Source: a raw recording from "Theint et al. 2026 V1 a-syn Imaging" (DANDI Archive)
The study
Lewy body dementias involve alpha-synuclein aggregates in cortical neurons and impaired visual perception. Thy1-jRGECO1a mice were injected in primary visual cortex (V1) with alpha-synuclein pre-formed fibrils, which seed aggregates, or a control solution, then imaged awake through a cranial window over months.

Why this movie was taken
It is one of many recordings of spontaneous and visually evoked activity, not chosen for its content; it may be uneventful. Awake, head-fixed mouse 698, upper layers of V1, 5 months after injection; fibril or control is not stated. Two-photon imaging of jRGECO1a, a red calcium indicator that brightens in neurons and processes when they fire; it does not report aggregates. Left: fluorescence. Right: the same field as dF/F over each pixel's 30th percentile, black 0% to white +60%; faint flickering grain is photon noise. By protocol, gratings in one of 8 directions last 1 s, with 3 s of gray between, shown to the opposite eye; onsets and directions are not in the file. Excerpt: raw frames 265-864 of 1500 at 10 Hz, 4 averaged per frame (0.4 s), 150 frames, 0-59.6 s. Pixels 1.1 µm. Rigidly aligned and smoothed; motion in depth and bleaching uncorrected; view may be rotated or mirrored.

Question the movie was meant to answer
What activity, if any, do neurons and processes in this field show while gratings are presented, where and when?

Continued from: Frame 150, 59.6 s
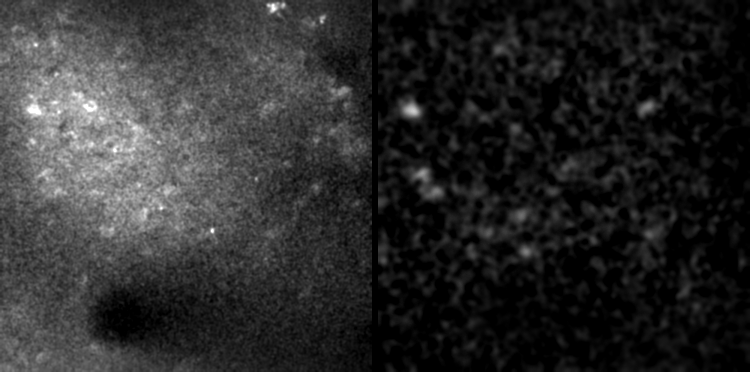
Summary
Upper-layer V1 neurons take up calcium when they spike or receive strong synaptic input, and jRGECO1a brightens, then fades quickly: its signal halves in about 0.11-0.18 s in V1 neurons of anaesthetised Thy1-jRGECO1a mice (PMC6181368). This network shows two kinds of activity. Weak neuropil rises recur against near-silence, and within them the vessel-side and dimmer tissue brightens every 4 s, at about 1.6-2.4 s of each cycle counted from the start. It is then on average 4-5% brighter than between these times, in all 15 cycles (1-9%), while the richest upper neuropil changes by less than 1%. Different compact elements, many of about soma size, also flare to 40-60% dF/F, often returning at the same sites. Many last one frame, which fits brief bursts and fast clearance, so brevity alone is not evidence of movement. Persistent deposits hold their contrast through the quiet spells at 22.8-24.0, 38.8, 47.6 and 54.8 s, so these probably reflect reduced activity. Small depth shifts remain possible, and overall fluorescence falls about 7% from beginning to end, probably partly by bleaching, which lowers later dF/F.

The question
The movie answers this largely for neuropil and partly for neurons. Neuropil on the vessel side rises for about 1 s in every 4 s, matching the protocol's 1 s grating and 3 s gray. A repeatable regional pattern at this period also appears in three other grating recordings from the dataset, but not in two recorded with a black screen. A visual response is therefore the best reading, as neuropil in mouse V1 responds to gratings more reliably than neighbouring cells (PMC5519560); movement or arousal triggered by the stimulus could contribute. The rise scales with the local indicator signal and is nearly absent above, unlike added screen light. Onsets and directions are missing, so neither latency nor tuning can be given. Compact elements lie mostly in and around the richest neuropil, with fewer in the dimmer tissue. Clear examples are 3.2-3.6, 13.2, 17.6, 33.2, 37.2, 40.8, 58.4 and 59.6 s. The movie cannot show any effect of fibrils.

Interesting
1. Two recurring soma-sized elements are active between the vessel-side rises and reliably low during them. One, at the tapering end of the richest neuropil, peaks near 0, 3.6, 7.2, 11.6 and 15.2 s, then at 33.2 s; the other, on its vessel-facing edge, near 8, 17, 20, 28, 41, 52 and 56 s. Gratings could suppress them, or they could respond after a grating ends (low to moderate confidence). Recorded onsets and directions, with longer gray periods, would separate these.

2. The 4 s rise is confined to one part of a field about 0.4 mm wide. That tissue may represent the stimulated part of visual space better, or the upper tissue may be suppressed (moderate confidence that the pattern is visual, low for either cause). Retinotopic mapping, running and pupil records, and a calcium-independent second fluorophore would test this.

3. Several bright puncta persist with little dF/F. They could be lipofuscin or jRGECO1a in lysosomes, where it co-localises with LAMP-1 and responds less (PMC4846379). I am moderately confident that they are not simply active neurons. Emission spectra, indicator-free littermates and LAMP1 staining would distinguish these sources; phospho-synuclein staining could test any relation to aggregates.

